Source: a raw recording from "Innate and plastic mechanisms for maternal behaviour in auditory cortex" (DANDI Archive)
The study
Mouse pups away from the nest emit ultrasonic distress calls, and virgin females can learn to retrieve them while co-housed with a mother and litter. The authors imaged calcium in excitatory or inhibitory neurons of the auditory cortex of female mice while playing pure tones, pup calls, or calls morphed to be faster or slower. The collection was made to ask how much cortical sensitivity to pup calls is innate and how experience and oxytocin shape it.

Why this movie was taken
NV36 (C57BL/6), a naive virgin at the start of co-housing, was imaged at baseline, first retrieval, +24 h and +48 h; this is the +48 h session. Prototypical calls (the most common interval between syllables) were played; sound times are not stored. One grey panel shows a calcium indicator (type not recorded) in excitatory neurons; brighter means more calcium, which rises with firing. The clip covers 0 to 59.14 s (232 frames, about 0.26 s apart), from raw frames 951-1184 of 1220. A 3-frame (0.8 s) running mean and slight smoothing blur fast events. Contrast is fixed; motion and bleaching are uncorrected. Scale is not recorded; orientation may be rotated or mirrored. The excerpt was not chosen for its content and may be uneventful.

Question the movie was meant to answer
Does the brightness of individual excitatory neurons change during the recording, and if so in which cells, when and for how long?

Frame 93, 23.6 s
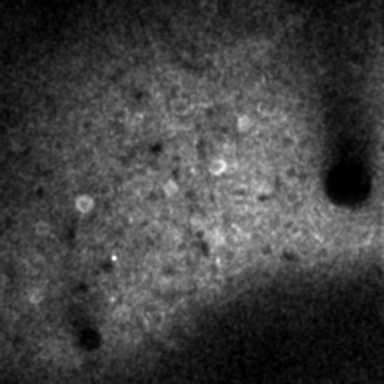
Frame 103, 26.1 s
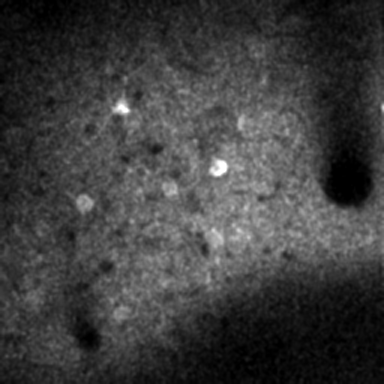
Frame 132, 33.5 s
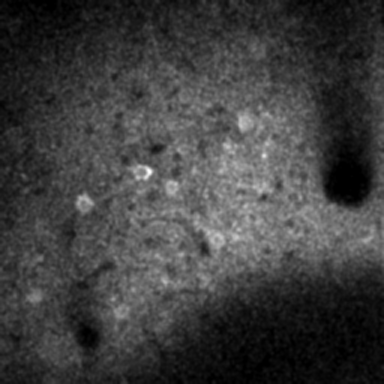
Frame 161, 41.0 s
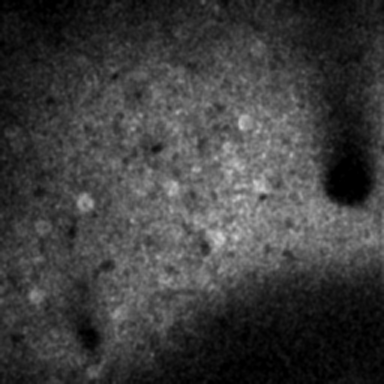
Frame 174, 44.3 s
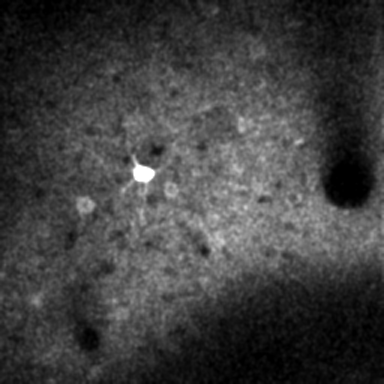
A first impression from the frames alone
Different elements light up in the slots that the strong neuron skips. Seen in the frames: at the two grid times when the strong soma is silent, near 23.6 and 54 s, the crescent's ring strengthens and a short streak below the vessel-side soma is lit in the same place. At the grid times when the strong soma fires, near 3.3, 13.3, 33.8 and 44.3 s, the sampled frames show no such streak, and the crescent is faint, partial or invisible. Inference: successive inputs could recruit alternative small ensembles, for example different call exemplars or competition through inhibition. A change of depth could also favour the crescent. However, a soma that normally clips the display is unlikely to vanish with a small focus change. The streak also appears off the grid at 49.4 s, the slots are few, and the pattern was chosen after looking.

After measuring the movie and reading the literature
A neuron answers two slots, skips every third
In one mouse played pup calls, one brain cell burst in four of six 10-second slots and skipped slots three and six, which fits (but does not prove) a choice among three recorded calls; the idea that another cell takes over in the skipped slots is not supported, because that cell's brightness mostly follows slight focus shifts.

What could not be tested comes first: sound times and call order are not stored, and each clip holds six slots of about thirty. No statement here about which call was played, or about inhibition, is measured.

The first reader proposed that when the brightest neuron misses its turn, a crescent-shaped cell and a short process light up instead. The misses are real. The neuron fires in 4 of 6 slots, and in the two misses shows nothing above 17 grey levels against about 150. The process does brighten at the start of both missed slots.

The exchange is not supported. Of six episodes in which the process lights, three fall in slots where the bright neuron fired, once only 1.5 s after grid time and almost as brightly. Two of six onsets on the grid is not unusual (p = 0.15). The crescent wanders over many seconds; its apparent preference grows if the grid is moved. Fine tissue texture at least 40 pixels away predicts it in held-out stretches (r = 0.82, null 0.30) and leaves no excess in missed slots. The likely cause is the crescent moving slightly in and out of the plane, since axial motion is uncorrected. That texture might carry some nerve-fibre activity, so this is strong, not final. The process is not explained by focus.

One result favours the reader in weaker form. With the bright neuron masked, the two missed slots resemble each other (r = 0.083) more than they resemble fired slots (0.000), and pairing slots three apart ranks first of 15. The three-slot similarity peaks at the grid phase, first of 40. It ranks 3 of 40 in the same mouse at first retrieval, but 18 at +24 h and 8 to 20 in three other mice. A different call driving a partly different set of elements would do this without competition.

The order fire, fire, skip, repeated, fits a cycle of the three calls named in the session title. At +24 h a soma that is probably the same (texture match r = 0.63) fires on raw trials 3 and 6 only, on the same clock. Against a fixed selectivity, it then ignores a position it answers at +48 h. Two nearby processes light in slots 1 and 2 but not 4 and 5. Random failure remains likely enough: each clip's spacing has a one-in-five chance.

Selective bursting in sparse auditory cortex cells is known (PMC7459331). The source paper could not be opened. All thirty slots, aligned to call identity and corrected for motion, would settle it.

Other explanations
1. Alternative ensembles through competition or inhibition (8%). For: streak onset in 2 of 2 skipped slots; slots 2 and 5 share a faint pattern (r = 0.083). Against: 3 of 6 streak episodes fall in fired slots; crescent excess is removed by the focus index; correlation with the strong soma is -0.38 (p = 0.07) for the crescent and -0.09 (p = 0.27) for the streak. Cause was never manipulated, so inhibition is untested.
2. Different elements driven by a different call, without antagonism (25%). For: streak onset in both skipped slots, not removed by focus; three-slot pairing rank 1 of 15. Against: streak-grid p = 0.15; two slots only; chosen after looking. Needs logs and all 30 slots.
3. Random response failure (35%). For: six slots, chance 3 of 15. Against: three-slot spacing in two sessions, rank 1 of 40 for the field.
4. Strong soma out of focus in skipped slots (3%). Resting ring at (84,203) unchanged (65.4, 64.3 against 61.3-64.2); ring at (171,188) is slightly low in slot 2 (44.0 against 44.3-52.3). Not enough to hide a burst.
5. Raw-data handling (<2% for the skips). The 3-frame mean blurs onsets by one frame; clipping hides burst size, not presence; frame differences are 4.9-5.6 everywhere, so no repeat or splice; rigid drift at most 1.5 px and corrected. Uncorrected axial motion is the likely source of the crescent effect. Excerpting to six slots can create an apparent period.

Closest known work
PMC7459331 (opened, passages), nearest: sparse auditory cortex cells in trained mice burst reliably to one learned complex sound and not another. Same: strong selective bursts in sparse cells. Differs: trained chords or noise, known stimulus, spikes recorded.
PMC5830453 (opened, passages): pup-call-tagged cells in mothers respond similarly to all pup calls. Differs: opposite tendency, other method.
PMC12685297 (opened, passages): different ensembles answer repeats of one sound and co-tuned ensembles rebalance; nearest to the first reader's idea. Differs: tones and holographic stimulation.
PMC4697675 (opened): meeting abstract on discrete local activity states and a recurrent-inhibition model.
PMC8387235 (opened, passages): co-housed virgins; no exemplar-level imaging in the passages read.
Left as new: only a possible example of one cell choosing among prototypical pup calls in a retrieving virgin, with call identity unverified.

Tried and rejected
First focus regression was contaminated by the soma's halo (strong soma R2 0.94); redone with clipping and 40 px exclusion and cross-validated. The strong soma is then not predicted (r 0.25-0.35, p 0.06-0.18) while the crescent is (r 0.78-0.82). In-sample R2 for the strong soma was still 0.35 (p = 0.03), so some neural signal remains in the index.
Search for blobs answering in at least two slots at phase 2: 1 in this movie (the strong soma), 1 at +24 h, 0 in NV36 first retrieval, NV39, NV32. Its blur would miss the thin streak.
Whole-field phase locking: rank 1 of 40 here and in NV39, 5 at +24 h, 4 in NV32 (value only 0.010), 36 in NV36 first retrieval, 40 with tones.
Streak onset coincides with both skipped slots for only 5 of 32 grid shifts, including the true one: suggestive, not significant given the choice after looking.

